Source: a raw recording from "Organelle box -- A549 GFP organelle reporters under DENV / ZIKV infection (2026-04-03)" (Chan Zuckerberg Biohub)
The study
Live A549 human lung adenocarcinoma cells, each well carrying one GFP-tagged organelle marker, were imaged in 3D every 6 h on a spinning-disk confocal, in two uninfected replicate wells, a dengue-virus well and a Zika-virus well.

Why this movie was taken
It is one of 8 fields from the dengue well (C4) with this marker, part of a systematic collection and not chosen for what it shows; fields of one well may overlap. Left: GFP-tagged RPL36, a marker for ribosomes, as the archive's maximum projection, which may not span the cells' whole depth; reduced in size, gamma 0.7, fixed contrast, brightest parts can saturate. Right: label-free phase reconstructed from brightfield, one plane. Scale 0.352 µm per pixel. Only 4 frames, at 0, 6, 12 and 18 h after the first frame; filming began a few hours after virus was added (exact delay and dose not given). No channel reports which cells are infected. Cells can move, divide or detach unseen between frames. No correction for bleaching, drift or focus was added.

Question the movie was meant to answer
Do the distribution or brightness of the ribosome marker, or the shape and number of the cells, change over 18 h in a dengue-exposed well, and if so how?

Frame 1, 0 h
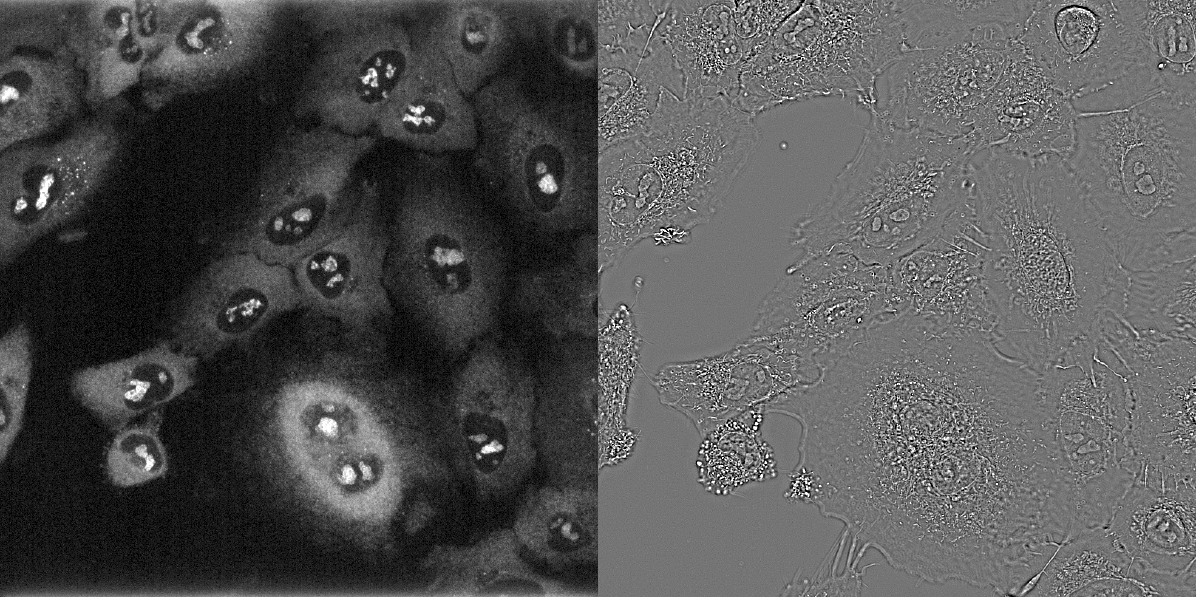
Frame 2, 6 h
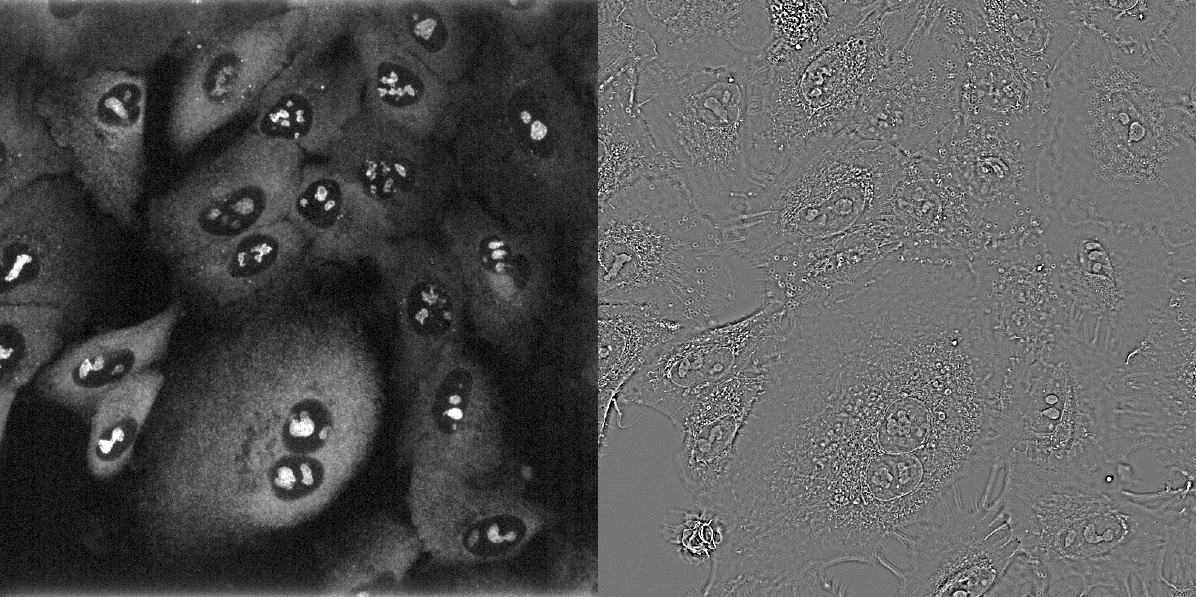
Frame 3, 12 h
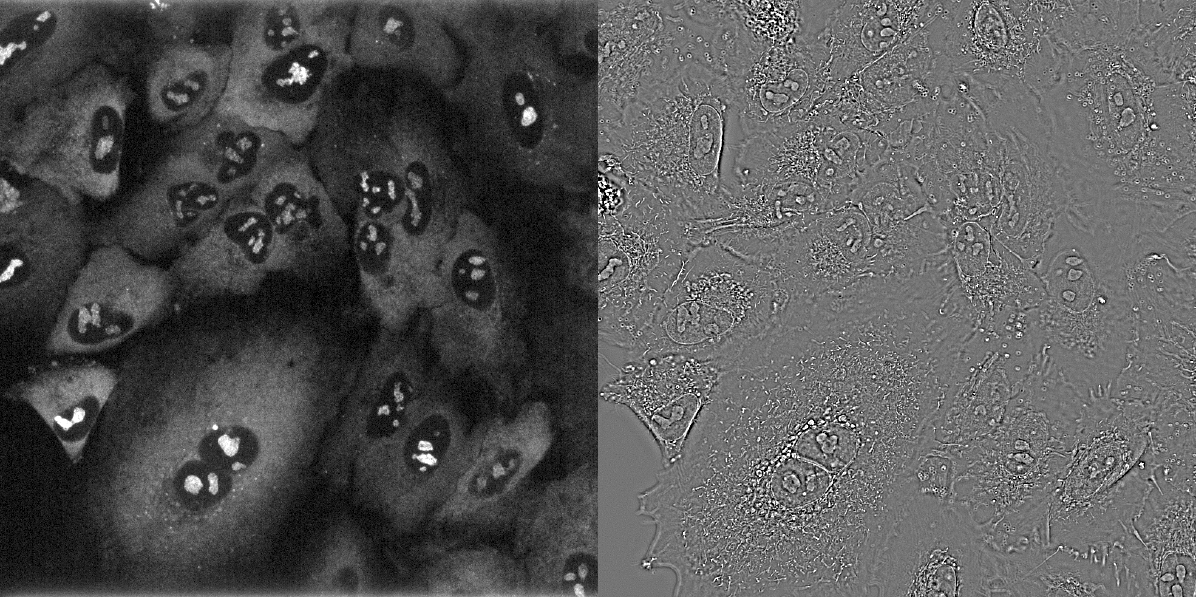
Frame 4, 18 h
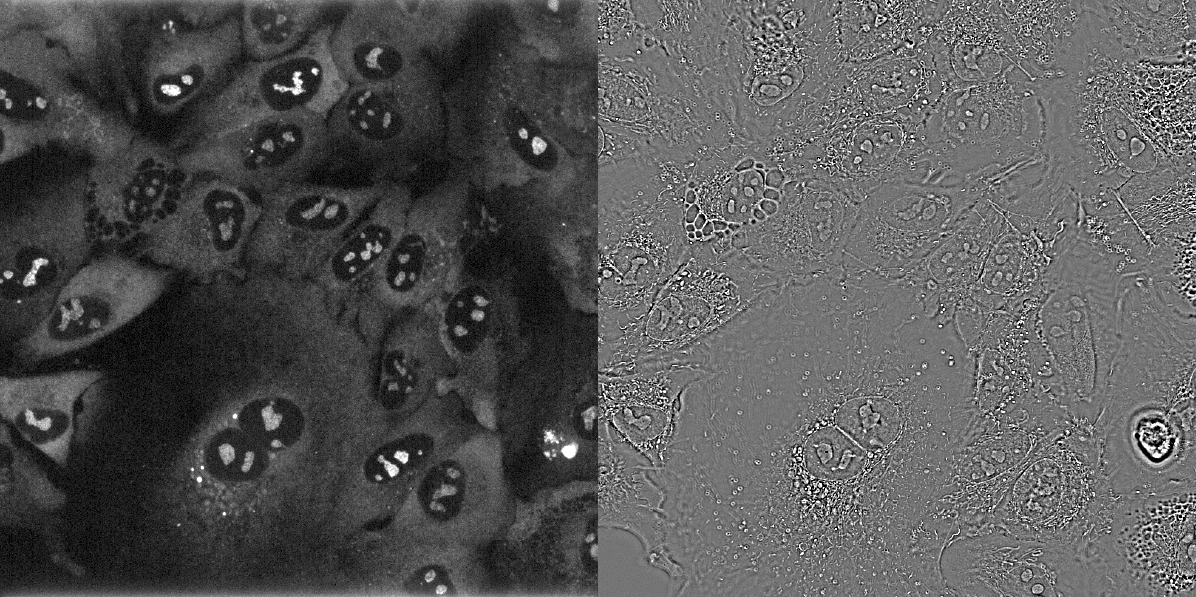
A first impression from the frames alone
A cell fills with close-packed RPL36-free vacuoles but keeps an intact nucleus and nucleoli. Seen: at 18 h one cell's nucleus is wrapped in round RPL36-free compartments. In phase they form a tight foam with clear interiors, and RPL36 remains in the thin cytoplasm between them. The nucleus still has several distinct, modest nucleoli and the cell is still spread. Other foamy cells appear at the opposite edge. At 12 h cells in this area had only small pockets against their nuclei. The earlier comparison found foamy cells in three dengue fields and none in the uninfected fields examined. Inference: this is a large volume of membrane-bound fluid gained in under 6 h without loss of nucleolar organization, so it looks more like a non-apoptotic vacuolating state than ordinary death. Swollen endolysosomes, macropinosomes and dilated ER are all open. Vacuoles containing no ribosomal signal do not decide between ER and endosomes.

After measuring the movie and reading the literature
Foamy cells in a dengue well at 18 h
By 18 h a lung cell in a dengue-exposed well was packed with clear, ribosome-poor bubbles; similar cells were seen in two other fields of that well and in one Zika field but not in two uninfected fields, though whether the virus causes them was not tested.

What could not be tested comes first: nothing here reports infection, the bubbles' membrane, or death, and all dengue fields come from one well. The finding is therefore a morphology, not a mechanism.

The morphology is real. At 18 h one spread cell in the main field is packed with close-set compartments: 13 segmented and 2 hand-measured, the seven largest 3.8-5.4 um across, each both a closed cell in phase and a hole in RPL36-GFP. Hole signal is 0.035-0.063 against 0.15-0.19 in cytoplasm. A maximum projection tends to fill holes, so it did not create them, though limited depth may exaggerate their emptiness; ringing in the reconstructed phase could sharpen walls but not make matching GFP holes. Their centres are about neutral in phase, so low-index fluid is an inference.

Foam is clear by eye in 3 of 3 dengue fields at 18 h and in 0 of 2 uninfected fields. The strict joint count was 7, 5 and 6 against 0 and 0; a looser one 11, 8 and 10 against 2 and 0, but it also gave 5 in one dengue field at 12 h, so it is not specific. The Zika field looks vacuolated by eye, yet scored 0 strictly and 4 loosely; the Zika repeat therefore rests on eye alone. Phase also sharpened with time, which may inflate late counts.

Three parts of the first reading fail or shrink. The 12 h 'pockets' are probably nuclear lobes, with a look-alike in an uninfected field. The cell cannot be matched to a 12 h cell, so its speed of change is unknown. Nucleoli are distinct but have the weakest RPL36 of ten nuclei, though other foamy cells have bright ones.

The best explanation is infection-driven, paraptosis-like vacuolation, about 50%; well stress, a bystander response and ordinary death remain. The nearest work I opened describes ER-derived vacuoles in Zika infection (review; myoblasts) and dengue-induced vacuoles in blood monocytes, linked to TNF. What is left as new is only this foam in dengue-exposed A549 cells. I could not open the primary Zika paper, and the record has no paper.

RPL36 exclusion cannot separate ER from endolysosomes. The archive's LAMP1 and NCLN wells could: a rim of one or the other would point to the origin. Blind scoring of all 8 dengue, 9 Zika and 17 uninfected fields, then viral antigen staining in replicate wells, would test cause.

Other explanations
Causes (exclusive of the 50% above):
1. Well-level stress unrelated to infection (crowding, medium, light, an inoculum component): about 25%. Uninfected fields also look crowded by eye at 18 h without honeycombs, but density was not measured and how the uninfected wells were treated is not stated.
2. Bystander interferon/TNF response: about 15%. Dengue co-culture vacuolates blood monocytes through TNF; untested here.
3. Ordinary dying cells: about 10%. Against: main cell spread, whole nucleus. For: rounded dying cells are present in the dengue fields at 18 h, and its nucleoli are dim.
Nature of the bubbles:
4. Endolysosomes or macropinosomes rather than ER (about 40%): clear, round and close-packed fits; RPL36 exclusion cannot decide, and no RPL36 rim was resolved. Phase-lucent macropinosomes occur with other stimuli (abstract only).
5. Fluid pockets outside the cell or between cells (about 10%): part of the foam follows the cell edge and GFP falls near background; the two-channel images cannot fully exclude it.
6. Lipid droplets: about 5%; compartments are darker than their walls.
7. Nuclear lobes or micronuclei: explain the 12 h 'pockets', an uninfected look-alike, and possibly some Zika GFP holes not seen in phase, but not the 18 h foam.
8. Imaging artefact: under 2%. A maximum projection fills holes rather than making them; it may not span the cell, so it could exaggerate how empty they look. Phase reconstruction may add ringing at walls, but GFP shows the same compartments. Excerpting to 4 frames hides the onset.

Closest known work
Nearest opened: PMC6971992, review: Zika makes extensive ER-derived cytoplasmic vacuoles, seen by time-lapse and EM, ending in paraptosis-like death. Same: large late vacuoles in flavivirus-exposed cells. Differs: Zika, with ER origin shown; here dengue exposure, origin unknown.
PMC7508361 (opened): Zika in human myoblasts, caspase-independent, paraptosis-like vacuolation. Other virus and cell.
PMC8121593 (opened): dengue co-culture of whole blood; 82.5% vacuolated cells against 24.1% mock at 24 h, linked to TNF. Same virus; blood monocytes in fixed smears, no virus release detected.
PMC5470047 (Monel et al. 2017, the primary Zika paper): tried, not available; whether it tested dengue or A549 is unchecked.
PMC7290589 (opened): Zika and interferon in A549; passages returned do not describe vacuoles.
PMC11496782 (opened): label-free phase imaging after virus infection; passages returned do not describe vacuoles.
PMC6169148 (abstract only): drug-induced phase-lucent macropinosomes.
Left as new: this foam in dengue-exposed A549 cells, in one well.

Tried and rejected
GFP-only dark-blob count: 355-685 per frame in every movie, no discrimination. Crowding index: 0 for the obvious main foam, so uninformative. Strict joint count: misses the Zika vacuoles seen by eye, so its zero is neither proof of absence there nor support. Looser count: 5 in DENV_7 at 12 h and 2 in an uninfected field, so not specific. Registration and field overlap: control within one frame 0.99999; real pairs at most 0.08 between fields and about 0.10 between frames; GFP values of 0.49-0.61 occur only at offsets near 580 px, thin edge strips. Dim nucleoli as a feature of foam: not general. Low-index interior: not established. Not done: blind scoring, counting foamy cells per total cells, cell density, the remaining 14 or more fields.

